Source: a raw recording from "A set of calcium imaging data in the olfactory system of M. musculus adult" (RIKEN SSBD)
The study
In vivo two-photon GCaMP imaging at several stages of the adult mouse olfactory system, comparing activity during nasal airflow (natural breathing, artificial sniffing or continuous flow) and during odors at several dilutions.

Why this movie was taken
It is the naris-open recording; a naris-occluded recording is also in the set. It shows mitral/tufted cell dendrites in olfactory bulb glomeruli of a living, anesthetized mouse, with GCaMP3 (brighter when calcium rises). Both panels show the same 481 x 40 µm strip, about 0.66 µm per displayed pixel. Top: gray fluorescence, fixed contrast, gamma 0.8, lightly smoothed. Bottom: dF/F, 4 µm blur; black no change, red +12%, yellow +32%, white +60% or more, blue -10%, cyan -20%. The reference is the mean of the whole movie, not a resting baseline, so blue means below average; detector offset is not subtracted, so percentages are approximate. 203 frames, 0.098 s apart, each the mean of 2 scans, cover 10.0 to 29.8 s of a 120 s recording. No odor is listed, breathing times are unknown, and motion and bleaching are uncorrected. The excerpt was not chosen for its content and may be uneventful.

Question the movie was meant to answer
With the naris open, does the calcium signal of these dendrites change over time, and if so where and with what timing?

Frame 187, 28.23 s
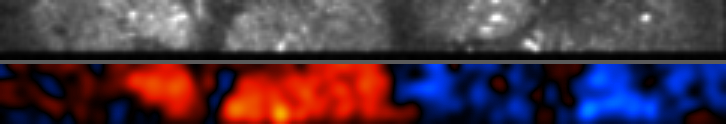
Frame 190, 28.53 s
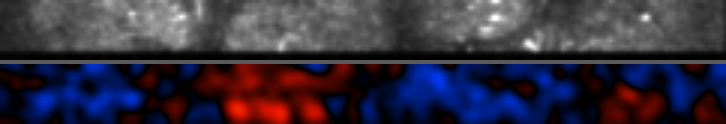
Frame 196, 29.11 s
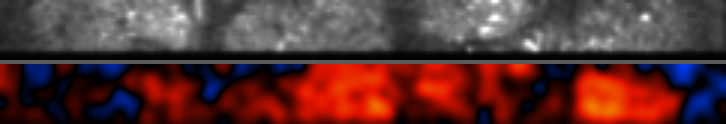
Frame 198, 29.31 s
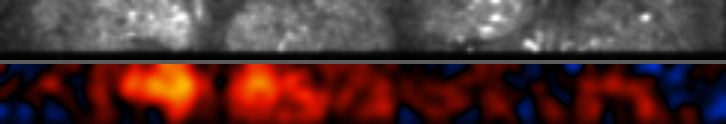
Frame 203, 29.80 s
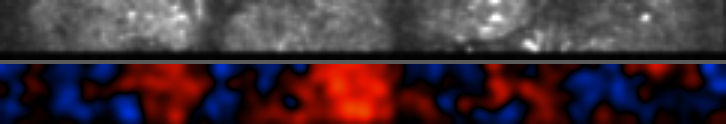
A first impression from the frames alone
Dendritic beats half a breath-like cycle apart in the same row. Seen: at 29.11 s the second's far half and the fourth's near part are up together. At 29.31 s both have dropped while the first's inner half peaks at about 16%. The notes measured this inner half beating about half a cycle out of step across the movie, and the beat falling to noise in the naris-occluded recording. Inference: different inputs favour opposite phases of the breath (for example inward and outward flow), or inhibition delays one group. Without a breathing trace the phases cannot be named.

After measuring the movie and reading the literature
Neighbouring smell units pulse oppositely with each breath
In one anesthetized mouse given no listed odor, one patch of smell-processing dendrites brightened while a neighbouring patch dimmed in 51 of 56 breath-like beats, and this pulsing was almost gone in a recording with the nostril blocked, although the brain kept moving at a similar rhythm.

What is missing comes first. There is no breathing trace, calcium-insensitive channel, axial-motion measure, second open-naris movie or second animal, so the cause of the timing difference is untested.

With the naris open, mitral/tufted dendrites in this strip pulse at 2.83 Hz, and one patch pulses against most others. The moment the reader picked is real: at 29.11 s the far half of the second glomerulus and the near part of the fourth stand at +18% and +19% and the inner first at +6%; two frames later they are +8%, +6% and +21%. Across the movie, the inner first and far second glomeruli opposed each other in 51 of 56 motion-defined cycles, and the inner first and fourth in 46 of 56. Phase is stable in eight windows. Of 24 responding strips, 19 lie near the second glomerulus in phase and 5, all in the first, lie beyond 120 degrees.

Breathing moves the brain, and every glomerulus shifts about 0.1 um at the same frequency. Removing that motion by regression halves or more than halves the beat but leaves the antiphase. A still image shifted by twice the measured amount changes these regions by at most 0.2%. In the occluded movie the motion is larger, at 2.65 Hz, yet the calcium beat is at or near noise and opposition is at chance or below: 21 of 53 cycles. Small residues remain there, one at the edge of the first glomerulus. Slow events show that the dendrites were still active.

Processing: smoothing and a movie-mean reference cannot create opposed timing. Two-scan averaging at 10.2 Hz leaves 3.6 samples per cycle, so a faster rhythm could alias and lead or lag signs are unsafe; antiphase itself would survive aliasing. The 20 s excerpt was not chosen for content, but persistence over the other 100 s is unknown.

That the signal is neural and breath-locked is a strong inference. Inhibition, a mitral/tufted mix, delay, or inputs preferring opposite flow all fit, and room odor is not separated from airflow.

The nearest opened paper, PMC7378796, already reports odor-free sniff locking in M/T calcium signals, with roughly opposite phases for tufted and mitral cells by electrophysiology. Naris closure uncoupling bulb activity is older, cited in PMC3166066. Left as new is a side-by-side dendritic example, which the likely, unread source (Iwata 2017) may itself plot. A sharp beat boundary inside the second glomerulus is most simply two abutting glomeruli.

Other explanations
1. Tissue motion. For: a 0.14 px (0.09 um) line at the same frequency, seen in all glomeruli; motion regressors explain 10-29% of variance in the open movie. Against: a static image shifted 0.3 px changes the three regions by at most 0.2%; occluded motion is larger while regressors explain only 2-4%; phases are not only 0/180. Axial motion is untested: the sharpness index is divided by brightness and so is confounded. At the bright G4 spot it varies about as much occluded (2.3%) as open (1.9%), which argues weakly against a focus change special to the open movie. Likelihood 0.07.
2. Blood-volume pulse or aliased heartbeat. 7.4 Hz would alias to 2.83 Hz. A separate weaker motion line at 3.65 Hz (3.98 occluded) may be the aliased heart (inference). A pulse should not vanish with occlusion. Likelihood 0.02.
3. Chance or filter ringing: contradicted by unfiltered counts, 51 of 56 against 21 of 53 occluded. Below 0.01.
4. Inhale- versus exhale-preferring inputs; 5. fixed delay of about 170 ms; 6. rhythmic inhibition of the G1 patch. All compatible and not separable here. Phasic suppression by clean-air inhalation is published (PMC6597857).
7. Odor in room air rather than airflow mechanics: not excluded, since occlusion removes both.

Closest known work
Nearest opened: PMC7378796. Same: anesthetized mouse, no odor, two-photon GCaMP in M/T cells locked to sniffs; by electrophysiology tufted and mitral cells prefer roughly opposite phases (2.75-5.63 vs 0.83-2.66 rad). Differs: cell bodies, GCaMP6f, measured breathing. Left as new: only a side-by-side example in dendritic fields, with an occluded control.
Others:
- Iwata et al. 2017 Neuron (no PMC id found, not opened): probably the source; would remove even that remainder if plotted.
- PMC6597857 (opened at matches): clean-air inhalation can excite or suppress imaged MTCs; artificial inhalation at 0.25 Hz, rare.
- PMC3166066 (opened at matches): 67% of respiration-monitored rat units synchronized; cites Philpot 1997 that naris closure uncouples M/T activity from respiration. Lidocaine on the olfactory nerve did not alter the pattern, a caution against assuming nerve drive.
- PMC13116878 (opened at matches): naris plug lowers basal glomerular calcium; no phases.
- PMC5890244 (opened at matches): cells of one glomerulus respond diversely; preferred baseline sniff phase no different from other cells.
- PMC5179112 (abstract only): odor-free respiratory excitation and inhibition.

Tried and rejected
- Lateral motion as cause: local and global shifts, static-shift model, regression; rejected on effect size and on occluded motion without calcium, though regression did lower amplitudes.
- Sharpness as an axial-motion test: inconclusive, confounded by brightness.
- Testing the occluded movie only at 2.83 Hz: insufficient, since its rhythm is 2.65 Hz; repeated there.
- Band-passed 98% of cycles as headline: replaced by 51 of 56 without band-pass.
- Broad correlation above 0.8 Hz is only -0.29, because slower events not shared by glomeruli dominate.
- A general two-phase split: rejected; only one patch is in antiphase and G3 and G4 near differ by about 65 deg.
- Finding the source in PMC: failed, searches exhausted.

